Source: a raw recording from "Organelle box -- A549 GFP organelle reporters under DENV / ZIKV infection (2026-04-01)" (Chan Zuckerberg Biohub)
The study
Live human A549 lung adenocarcinoma cells, each well carrying one GFP-tagged organelle marker (SEC61B, TOMM20, EEA1 or CLTA), were imaged in 3D every 6 h on a spinning-disk confocal, uninfected or after adding Dengue or Zika virus. For CLTA there are two wells per condition and 52 fields in all, collected so organelle and cell appearance can be compared between conditions over time.

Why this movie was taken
It is one uninfected control field (well D1), not chosen for any event. Left, GFP-tagged CLTA, a marker for clathrin-coated vesicles, as a maximum projection that may not span the full cell depth, shown with gamma 0.7 and fixed contrast; the brightest parts can saturate. Right, label-free phase, one plane, reconstructed from brightfield. Scale 0.352 µm per pixel. Four frames, at 0, 6, 12 and 18 h after the first; filming began a few hours after virus was added to the infected wells. Cells can move, divide or detach unseen between frames. Bleaching, drift and focus are uncorrected. Nuclear and membrane predictions are not shown.

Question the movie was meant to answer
Without virus, how do the CLTA signal and the cells' shape, number and position compare across the four time points, as a baseline for the infected wells?

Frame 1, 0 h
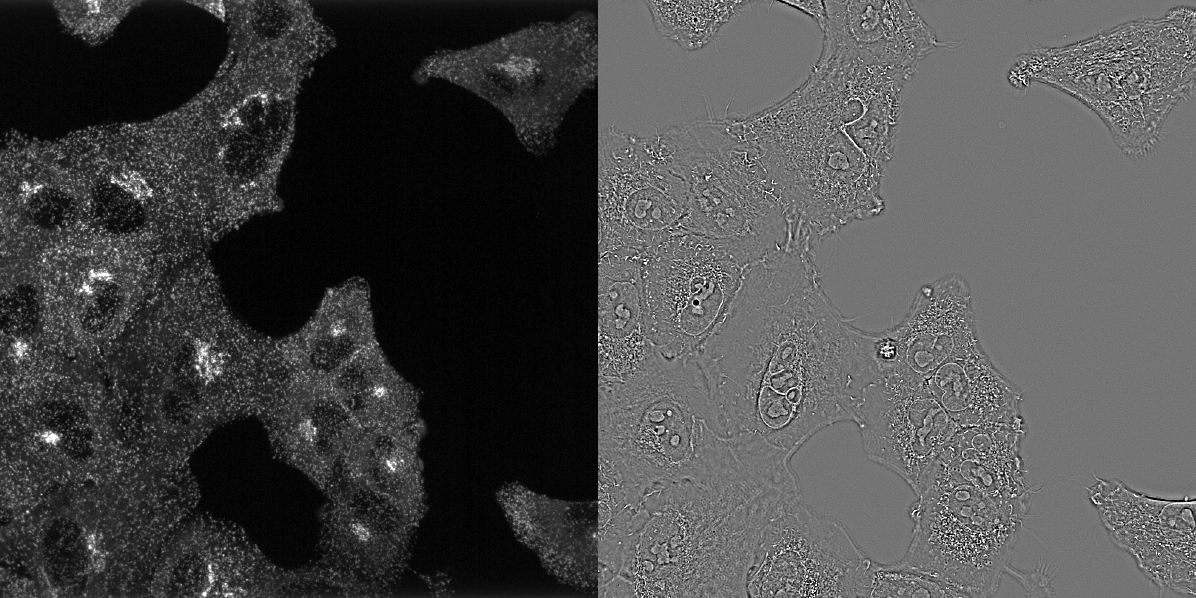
These A549 cells are running clathrin traffic at two main sites at once, and GFP-CLTA, a light chain of the clathrin coat, reports both. In cells generally, clathrin assembles on the plasma membrane to pull in receptors and their cargo, and on the trans-Golgi network and endosomes to sort proteins toward lysosomes. Surface pits form and uncoat within a minute or so, so frames 6 h apart can show only the standing distribution, never single endocytic events. Dengue and Zika commonly enter cells through clathrin-coated pits; this uninfected field shows how the coat and the cells behave without them.

At the start, both pools look intact. Fine puncta spread to the cell margins, probably mostly coated pits and vesicles, while a dense cluster beside most nuclei is probably Golgi and endosomal clathrin. It varies from a compact spot to a ribbon curving around the nucleus. Nuclei exclude the marker; the puncta across them probably lie above or below in the projection.

The cells form a spread, subconfluent epithelial sheet with open gaps, plus separate cells across bare substrate. Phase shows flat cells with clear nucleoli and no obvious mitotic rounding. A few, including a large central cell, appear to have multiple or lobed nuclei.

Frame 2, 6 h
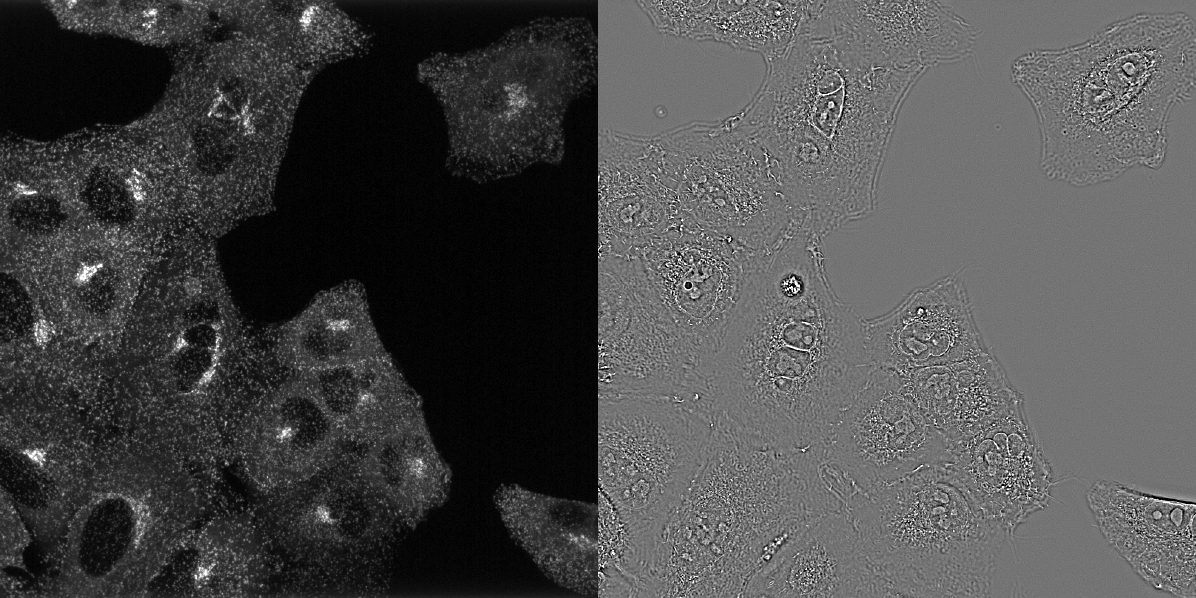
The sheet has closed its enclosed gap: cells of the neighbouring cluster and those below have spread into the bare patch, about 1,400 µm² at first, leaving only a thin slit. Cells bordering free space probably push out actin-driven lamellipodia until they touch a neighbour. The separate upper cell has also changed, losing its tapered extension and flattening into a broad polygon, so shape and position shift markedly within 6 h without virus.

The clathrin system keeps its two-pool layout, with GFP-CLTA puncta still reaching the margins. The perinuclear pool has rearranged: in the large central cell a compact patch has become a ribbon curving around its closely packed nuclei or lobes, and the upper multilobed cell now has branching strands. Golgi and endosomes probably repositioned along microtubules as cells moved, though a focus change could contribute.

A granular round body, probably the one that lay where the central cell meets the neighbouring cluster at 0 h, now sits beyond the central cell's nuclei, with faint matching CLTA signal; it may be cell debris carried on the surface, or engulfed. No mitotic rounding is visible.

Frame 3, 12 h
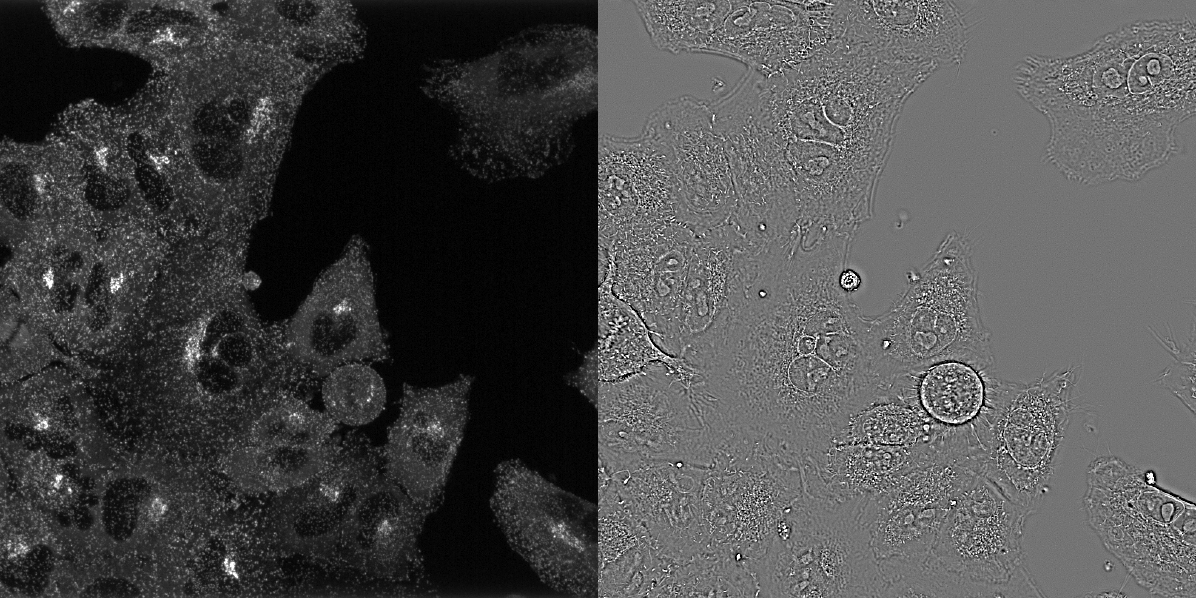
Cells are now proliferating as well as migrating, and several have probably divided unseen in this interval. In the right-hand cluster, one cell has rounded to about 22 µm, with thin retraction fibres still anchoring it, so it is probably in mitosis; a band across its middle may be the metaphase plate. Its GFP-CLTA is spread through the sphere and along its edge, with a few brighter spots and no single perinuclear cluster, as expected when the Golgi disperses. In other cells, coated pits persist in early mitosis but stall [PMC3924242]. Early death is less likely, since it is smooth and unblebbed.

Just beside it, two small cells press together along a straight boundary where one cell with one nucleus lay before. Only one shows a clear CLTA cluster, so they are probably recent daughters. In the left of the sheet, two narrow, parallel nuclei carry compact clusters on opposite outer sides where one nucleus seemed to sit, and a similar pair lies nearer the upper-left bay. A thick, drawn-in cell at the field's left margin, with retraction fibres and no cluster in view, may also be rounding.

The central cell's perinuclear pool has moved to the other side of its nuclei or lobes. The separate upper cell keeps its pool beside two nuclei, but fainter and blurred, probably out of focus.

The granular body, if the same one, now sits at the sheet's edge, favouring surface debris over engulfment.

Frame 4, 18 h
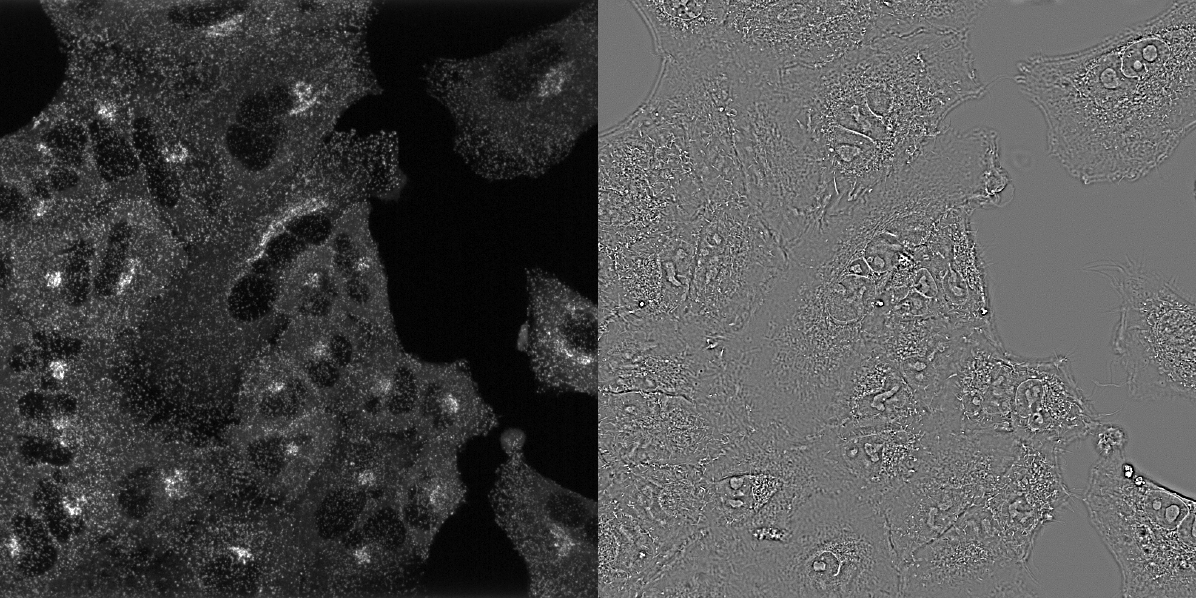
The sheet is growing and spreading together, and the probable mitosis seems to have finished. The rounded cell is gone, and small, flat cells with compact perinuclear GFP-CLTA pack its neighbourhood: the cluster has about ten cells, against about seven at 12 h and five before. The two small cells that lay pressed together at 12 h are now flatter, and each has a compact cluster, as expected when daughters respread and rebuild Golgi and endosomes. The rounded cell's own daughters cannot be traced, and its detachment remains possible.

Cells now cover about 80% of the field, up from 68%, the largest gain of any interval, mostly by advancing into the right-hand free space; the upper-left bay keeps shrinking. A broad, thin lamella, probably from the large central cell, carries puncta but few phase-visible organelles. That cell's clustered nuclei or lobes now form an arc, with its clathrin ribbon stretched alongside toward the lamella. Crowding neighbours and microtubule-based positioning probably reshaped both.

The separate upper cell's perinuclear pool is sharp again, supporting the idea that focus caused the 12 h blur. The left pair keeps its outer clusters.

Over 18 h, uninfected cells kept both clathrin pools while changing shape, position and probably number, so such changes alone would not indicate infection.

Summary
These A549 cells keep clathrin in two standing pools while they migrate and probably divide. GFP-CLTA puncta reaching the cell margins are probably mostly coated pits and vesicles; perinuclear clusters are probably clathrin on the trans-Golgi network and endosomes. In cells generally, these pools handle uptake and sorting.

At 0 h both pools were present in a subconfluent sheet with open gaps. By 6 h cells had spread across the enclosed gap, leaving a thin slit, and several perinuclear clusters had changed shape. At 12 h one cell had rounded up, with dispersed CLTA and retraction fibres, so it was probably in mitosis. Beside it two small cells pressed together where one had been, and two pairs of narrow nuclei lay in the left of the sheet, suggesting several unseen divisions. By 18 h the rounded cell was gone, the pressed pair had flattened with a compact cluster each, small cells packed the neighbourhood, and the sheet had advanced into much of the remaining free space. Interphase cells generally kept the two-pool layout; the separate upper cell's pool was only blurred at 12 h, probably by focus.

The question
The movie answers this partly. All four frames show peripheral puncta and perinuclear clusters persisting without virus, while cluster shape and position vary between cells and times. Cell shape and position change strongly: cells cover about 56, 63, 68 and 80% of the field in turn, with gap closure by 6 h and a new lamella by 18 h. Cell number probably rises: the right-hand cluster has about five cells at 0 and 6 h, seven at 12 h and ten at 18 h by eye, though no complete division was seen and cells also cross the field edges. No widespread rounding or loss of cells is evident. Mean CLTA signal per cell area falls by about a tenth. Most of the other fields checked, uninfected and infected, fall similarly, so bleaching, thinner cells or focus are likelier than lost clathrin. Fewer than 0.1% of pixels saturate, but mainly in the brightest clusters. One field cannot define the range of normal variation or any viral effect.

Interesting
1. The large central cell holds several close nuclei or lobes throughout, with a clathrin ribbon that changes sides between 6 and 12 h and lies toward a broad lamella at 18 h. This could mean failed cytokinesis and Golgi reorientation during migration. I am fairly sure of the arrangement, but not of its cause or the lamella's owner. Nuclear, membrane, Golgi and centrosome markers filmed every few minutes would test it.

2. The left pair of nuclei keeps compact CLTA clusters on opposite outer sides at 12 and 18 h. Daughters may retain mirror-image Golgi positions for hours after division. Confidence is moderate that they are sisters, low that this is general, although neighbouring nuclei with outer clusters also appear in another field of the same well. Lineage tracking with Golgi and centrosome markers across many divisions would show.

3. Behind the central cell's nuclei at 18 h, CLTA puncta are about as numerous as in the lamella but dimmer, and they brighten again toward what is probably the cell's thin rear margin. Bright coats may favour thin, well-focused regions rather than the front as such; cell thickness or focal depth could explain all of it. Confidence is low. TIRF imaging of CLTA with a membrane marker and transferrin uptake would separate these.

